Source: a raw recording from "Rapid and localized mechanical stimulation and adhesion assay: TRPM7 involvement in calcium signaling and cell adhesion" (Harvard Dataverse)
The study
The authors vibrate the gel beside human umbilical vein endothelial cells (HUVECs) with a glass probe and image intracellular calcium. One series varies the gel coating (full, low or no fibronectin); another compares TRPM7 siRNA with non-targeting siRNA.

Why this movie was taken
It is one of many single-field recordings collected to compare conditions, not chosen for what it shows. This one is the full-coating control (dish 1, cell 7): 20 kPa polyacrylamide gel, crosslinker-activated and fibronectin-coated, no siRNA, 37 C. Left: DIC. Right: same field, YPet/ECFP ratio of the Cameleon calcium sensor (higher = more calcium); log colour scale: blue 1.5 or less, cyan 2.0, green 2.7, yellow 3.7, red 5 or more. Brightness follows sensor fluorescence; colour in dim areas is unreliable. 40x widefield; pixel size about 0.4 µm (inferred), no scale bar. 15 frames, unevenly spaced, at 0, 30, 60, 90, 120, 233, 238, 249, 259, 269, 280, 290, 320, 350 and 380 s. The stimulus falls in the gap between frames 5 and 6: probe set about 6 µm from the cell edge, vibrated briefly (about 207 Hz), lifted. Vibration is not filmed; probe position is not logged. Fluorescence was smoothed and background-subtracted; no bleach or drift correction.

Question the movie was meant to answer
Does the calcium ratio in the cell differ before and after the vibration, and if so where and for how long?

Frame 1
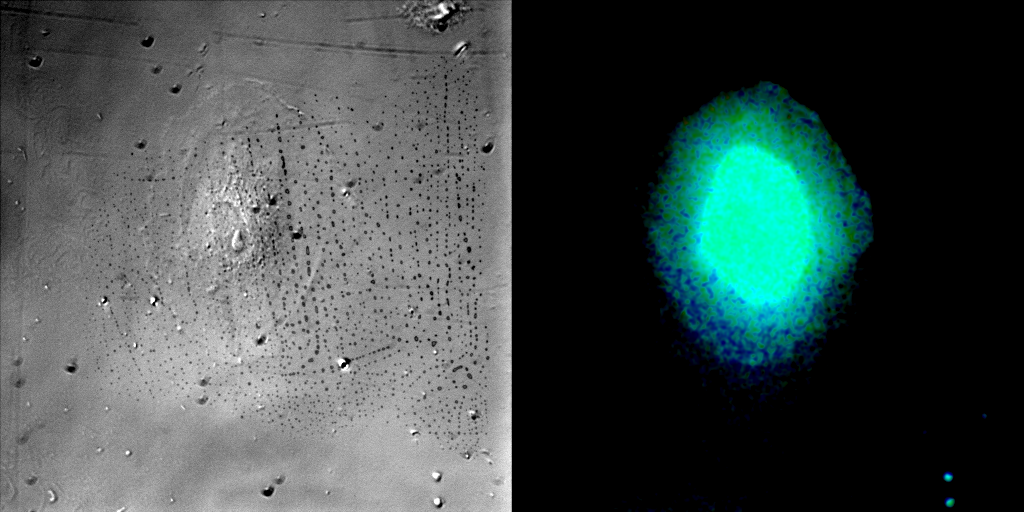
A single endothelial cell is spread on a soft, fibronectin-coated gel and appears to be at rest, with calcium low and even through its thick centre. In a vessel, these cells sense flow and stretch. Pumps normally hold cytosolic calcium near 100 nM, far below the levels outside the cell and in the ER, so opening a channel in either membrane can produce a fast signal. When calcium binds Cameleon, its calmodulin folds onto a partner peptide, bringing ECFP and YPet closer and raising the ratio.

The experiment asks whether shaking the gel pulls on the cell through its integrin–fibronectin attachments and opens such a pathway. TRPM7, a stretch-responsive channel in some studies, is the candidate tested elsewhere in this series; this cell keeps its normal TRPM7.

In DIC, the granular, organelle-rich body surrounds the likely nucleus and thins into a broad lamella. The ratio over that body is just above 2, with no hot spot or wave front. The bright oval reflects thickness and sensor amount, not extra calcium, and the mottling in the thin margin is mostly low-signal noise. One frame cannot show that this baseline is stable; the next four unstimulated frames will test that.

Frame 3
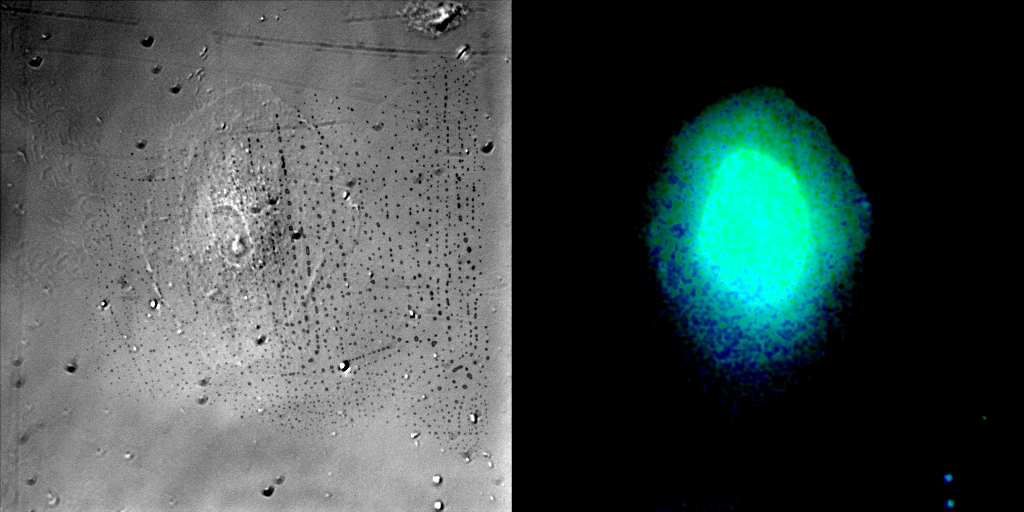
The cell is still resting, and it keeps cytosolic calcium low without any stimulus. Through the third frame (60 s by the acquisition schedule), the ratio over the organelle-rich body stays near 2, with no spike or spreading wave. Calcium leaking in from outside and from the ER is therefore probably balanced by the plasma-membrane and ER pumps. Endothelial cells can also fire calcium spikes spontaneously; none appears in these samples, though one lasting only a few seconds could fall between them.

The ratio slips slightly, most clearly at the end of the cell body away from the better-defined lamella, where the body's border also softens. A small calcium decline is possible, but the nuclear outline and cell margins sharpen in DIC over the same interval, so a focus shift, perhaps with faster YPet bleaching, is a likelier cause. The slip matters later: the baseline is quiet but not perfectly flat, and a response to vibration must exceed this drift.

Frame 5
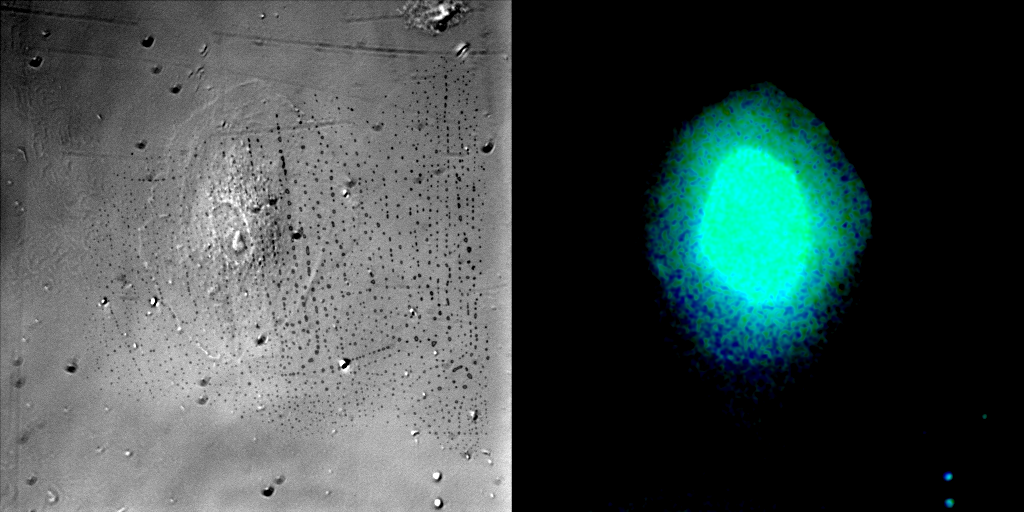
The cell keeps calcium low through its last unstimulated sample (120 s by the acquisition schedule), still balancing calcium entry against extrusion and ER uptake. The ratio over the organelle-rich body remains near 2.1, and neither the body nor the thin lamella shows a local rise, spike or wave. The cell is not motionless, though: on one side of the broad lamella, at the far end from the earlier slip, the margin draws back about 3 µm between 0 and 120 s while other parts of the outline hold. Lamella edges commonly retract when actomyosin pulls faster than actin assembly pushes, so this is probably ordinary edge turnover. It needs no visible change in bulk calcium.

The earlier slip at the opposite end of the body has not deepened: that end partly recovers while granules and the nuclear outline change focus in DIC. This makes focus the likelier cause and weakens YPet bleaching as the main explanation, since bleaching should not reverse. A tiny calcium fluctuation remains possible.

Five samples thus give a quiet calcium baseline with small wobble, in a cell whose edge is already moving. The next sample comes after the vibration and a gap of nearly two minutes.

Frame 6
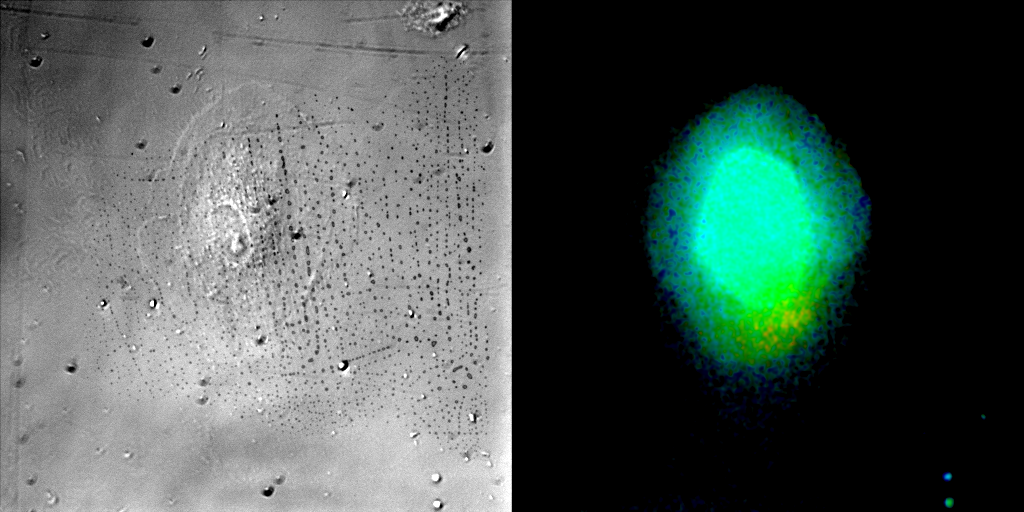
After the vibration, the cell holds a local calcium elevation at one end. In this first post-stimulus sample (233 s by the acquisition schedule), Cameleon's ratio rises from about 2 to roughly 3, locally about 3.3, in the thin cytoplasm just beyond the end of the body that wobbled earlier. The adjacent body rises to about 2.4, while the rest stays within a few percent of baseline. This far exceeds the baseline drift.

The graded fall-off suggests calcium entering or being released at that end, with buffers, pumps and ER uptake limiting its spread. In similar vibration experiments on HUVECs, about a fifth of cells responded only near the probe, and removing extracellular calcium abolished most responses (PMC3203865). Stretch-opened entry near the probe is therefore plausible here, but neither the probe nor the channel is shown. An earlier whole-cell wave is unlikely: imaging resumed as the probe was lifted, and in another control cell of this series a whole-cell rise was still evident 14 s after its peak.

The sensor also brightens at that end out to the tip, as expected if FRET boosts YPet, so this is no sign of contraction. At the opposite side, the lamella margin has drawn back about another 4 µm, leaving fine spikes outside it that look like retraction fibres. It was already retracting before the stimulus, at a similar average pace, so the vibration need not be the cause.

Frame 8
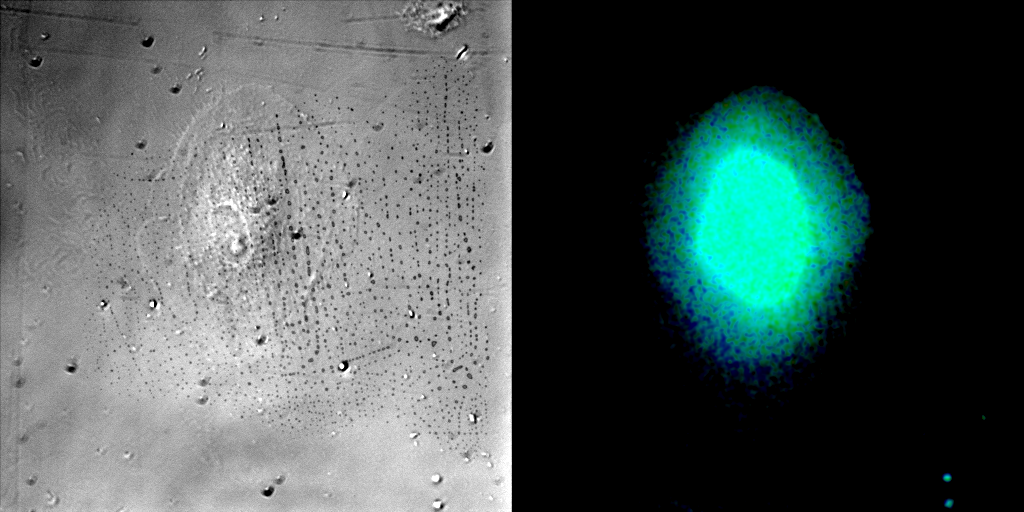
The cell clears most of its local calcium rise within seconds. By the acquisition schedule, about 60% of the excess is gone between 233 and 238 s: the ratio beyond the end of the body drops from roughly 3 to 2.3, and by 249 s to about 2.1, where a fifth of the excess remains. The adjacent body also returns close to baseline.

Entry or release has therefore probably slowed or stopped, while diffusion into the larger cytoplasm, plasma-membrane pumps and ER uptake remove the excess. A sustained leak through torn membrane is unlikely. The remainder fades in place and no wave crosses the body, so these samples give no sign of regenerative release through ER IP3 receptors. That was not inevitable: in another control cell of this series, a rise that was local in the first sample had swept the whole cell 5 s later. In HUVECs, blocking PLC or emptying the ER turns most vibration responses local (PMC3203865), so this cell looks like one in which the ER amplifying step did not fire. The peak came at or before the first sample, so its size and onset are unknown.

The extra sensor brightness at that end falls along with the ratio, and the cell's margin there does not retract, which fits FRET rather than a change of shape.

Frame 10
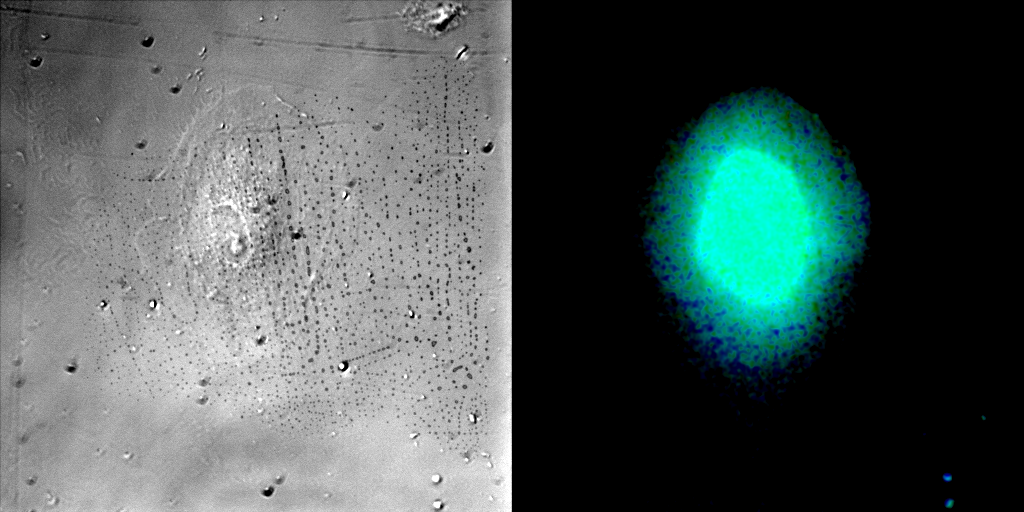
The cell is nearly back at rest, with a faint local excess still draining. Across 249–269 s by the acquisition schedule, Cameleon's ratio remains close to 2.1 throughout the organelle-rich body. In the thin cytoplasm that had reached about 3, it eases from about 2.12 to 2.06, now no higher than the rest of the margin. But that end read lower, about 1.96, before the stimulus, so roughly an eighth of the excess is still there at 269 s. The fast fall has thus given way to a slow tail, as expected when pumps and ER uptake finish off a small load, perhaps slowed by calcium leaving buffers and the sensor.

No second rise, oscillation or delayed wave appears. In other endothelial cells, store release can set off repeated spikes or a plateau of store-operated entry; neither is evident here, so a small, self-limited calcium pulse fits better. That does not identify its source, because either brief entry through stretched channels or a small ER release could end this way.

In DIC the nucleus and most of the outline hold, including the margin of the responding end. The lamella margin that had been retracting on the other side is now almost still.

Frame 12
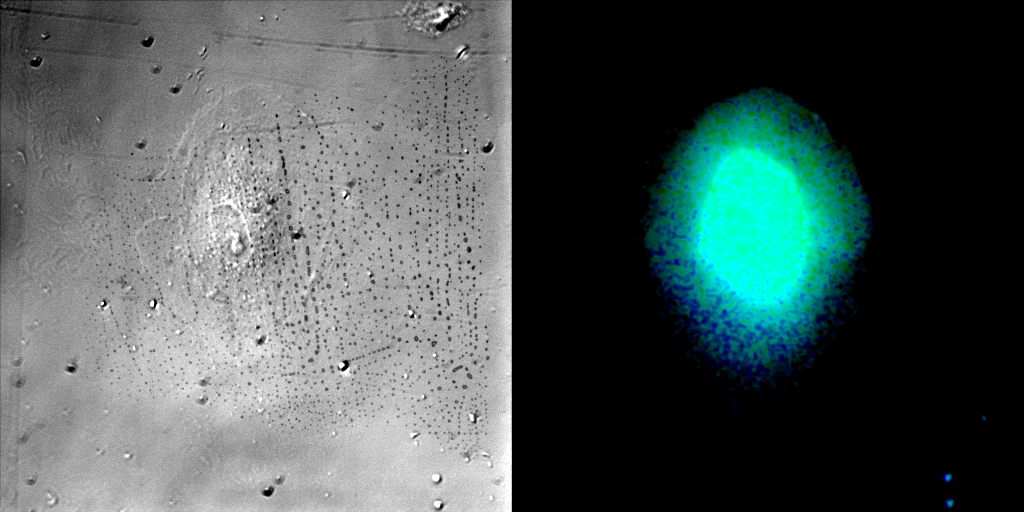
The cell finishes clearing its calcium pulse, nearly a minute after the rise was first seen. Over 269–290 s by the acquisition schedule, Cameleon's ratio in the thin cytoplasm of the responding end slips from about 2.06 to 1.96, its own level before the vibration, so the slow tail is over. The organelle-rich body remains near 2.1. Pumps and ER uptake are therefore probably again matching the resting leak, and there is no undershoot: that end simply reads lower than the rest of the cell at rest too.

At 280 s the ratio dips slightly along one flank of the body and edges up along the other, then largely evens out by 290 s. A small shift between the YPet and ECFP images, or in focus, would produce such paired, opposite changes more easily than calcium moving across the cell.

The full return to baseline further weakens the case for lasting membrane damage or sustained store-operated entry. In DIC the cell's outline scarcely changes over these samples, and the lamella margin that had drawn back stays where it stopped.

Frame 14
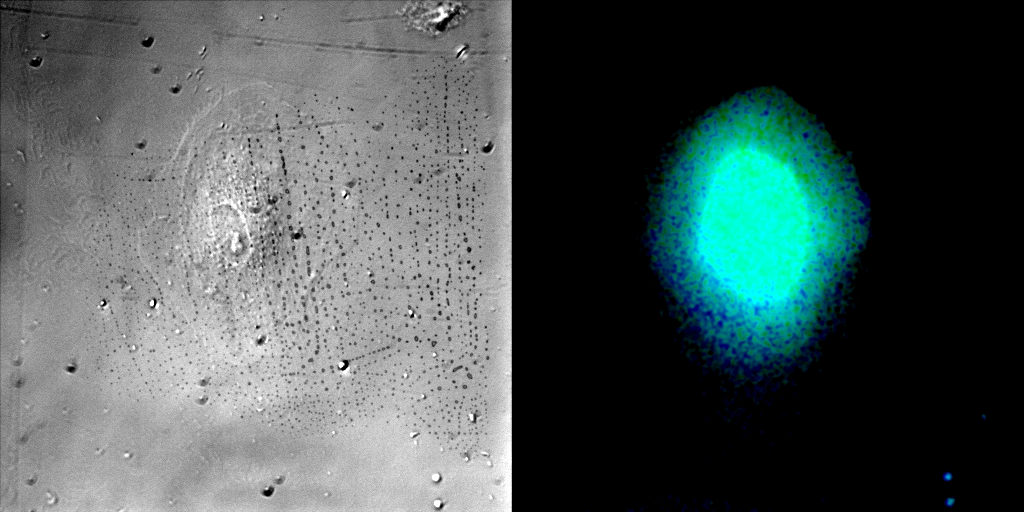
The cell remains at rest, with no return of the calcium signal almost two minutes after the rise was first seen. Over 290–350 s by the acquisition schedule, Cameleon's ratio stays close to 2.1 across the organelle-rich body. It lifts by under 2% on average across the body at 320 s, slightly more in the thin cytoplasm of the responding end, and settles again by 350 s. This is about as large as the pre-stimulus wobble, and the DIC image shifts between the same samples, so focus or position explains it at least as well as calcium.

The responding end is otherwise at its pre-stimulus level. The slower sampling could miss a brief spike, but a sustained plateau would have shown. Resting entry and extrusion are probably still balanced, so the pulse left no visible lasting change in calcium handling. Most of the outline holds, while the previously retracting lamella margin moves in by less than about 1 µm, with fine spikes still along it.

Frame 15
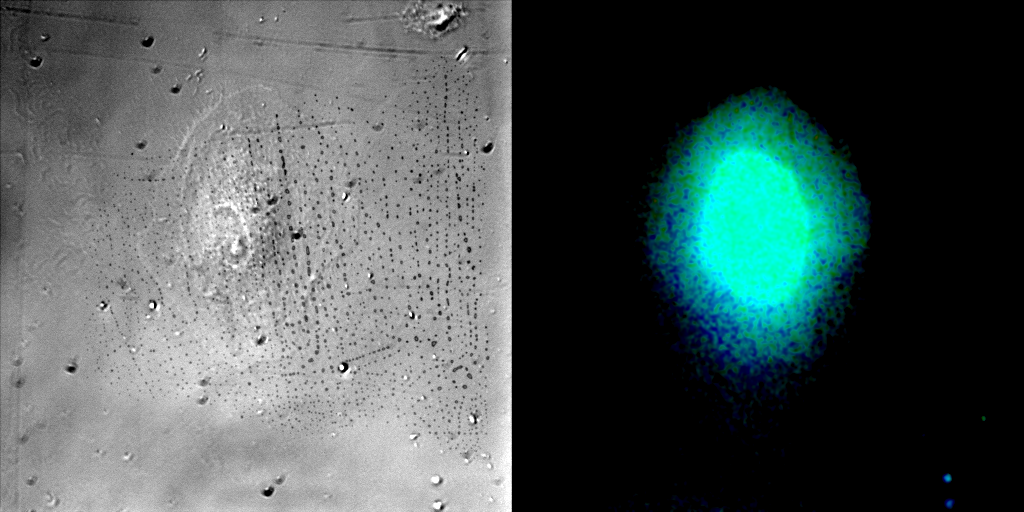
The cell ends the recording with calcium still low about two and a half minutes after the rise was first seen. From 350 to 380 s Cameleon's ratio stays near 2.1 across the organelle-rich body. The end that responded stays at its own pre-stimulus level, and the scattered high specks in the thin margin are dim-signal noise. In DIC the nucleus and most of the outline hold, beyond a small shift in focus and position, while the spiky lamella margin creeps inward by up to about 1 µm. Slow edge retraction therefore continues while bulk calcium is at rest.

For the question asked, calcium does differ after the vibration, but locally and briefly: it is high at one end at 233 s, about 60% cleared by 238 s and 80% by 249 s, and back to baseline by about 290 s. Pumps and ER uptake probably restored the resting balance, which they now hold. Onset and true peak lie in the unsampled gap. One control cell cannot separate integrin-coupled entry, through TRPM7 or another channel, from ER release; the coating and siRNA comparisons address that.

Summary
This endothelial cell holds cytosolic calcium low, probably by balancing entry and ER leak against plasma-membrane pumps and ER uptake. Times follow the acquisition schedule. From 0 to 120 s the Cameleon ratio over the organelle-rich body stayed near 2.1, with a small wobble that was probably focus. The cell was vibrated in the unsampled gap after 120 s. At 233 s calcium was raised at one end, with a ratio of about 3 (locally 3.3) in the thin cytoplasm and about 2.4 in the adjacent body. About 60% of the excess was gone by 238 s and 80% by 249 s; a faint tail lasted past 269 s and reached baseline by about 290 s. Diffusion, pumps and ER uptake probably cleared it once entry or release slowed. The cell then stayed near baseline to 380 s, without a second rise or a wave. Separately, one lamella margin away from the responding end retracted by about 3 µm before the stimulus, about 4 µm across the gap and a further 1–2 µm afterwards. The movie is consistent with a brief local mechanical response, but does not identify the calcium source or the force-sensing molecule.

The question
Partly answered. The calcium ratio does differ after vibration: it is higher at one end of the cell at 233 s than in all five baseline frames (0–120 s), by far more than the baseline wobble. The rest of the body stays within a few percent of baseline. The excess is 40% at 238 s, 20% at 249 s, 13% at 269 s and gone by about 290 s through 380 s. Its start, true peak and full duration are unknown because of the gap. An earlier whole-cell wave is unlikely, since imaging resumed as the probe was lifted and another control cell's whole-cell rise was still evident 14 s after its peak. The peak lies in dim cytoplasm, so its value is uncertain. Without an unvibrated recording, cause is inferred from timing, and one cell cannot test fibronectin or TRPM7.

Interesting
First, the rise stayed at one end and did not invade the body, whereas another control cell in this series went from a local rise to a whole-cell one within 5 s. In similar HUVEC experiments about a fifth of cells respond only locally, and blocking PLC or emptying the ER makes most responses local (PMC3203865). Here channels near the probe may have opened while ER release stayed below the threshold for a wave; sure of the locality, unsure of the cause. Log the probe position, image continuously, and compare calcium-free medium with ER store depletion.

Second, the excess cleared in two phases: most within 5 s, then a tail of some 30–50 s. A thin periphery has much membrane per volume and drains into the larger body, so diffusion and pumps could both act fast; the tail may be slow pumping or calcium leaving buffers. The fall is clear, its mechanism a guess. Image at 10 Hz while blocking PMCA or SERCA.

Third, the retracting lamella margin carries fine spikes, probably retraction fibres, after the gap. The inward movement is clear and began before the stimulus, and its average pace across the gap was only slightly faster, so a link to vibration or calcium is doubtful. Film the edge in a labelled-membrane cell with locked focus, with and without vibration.

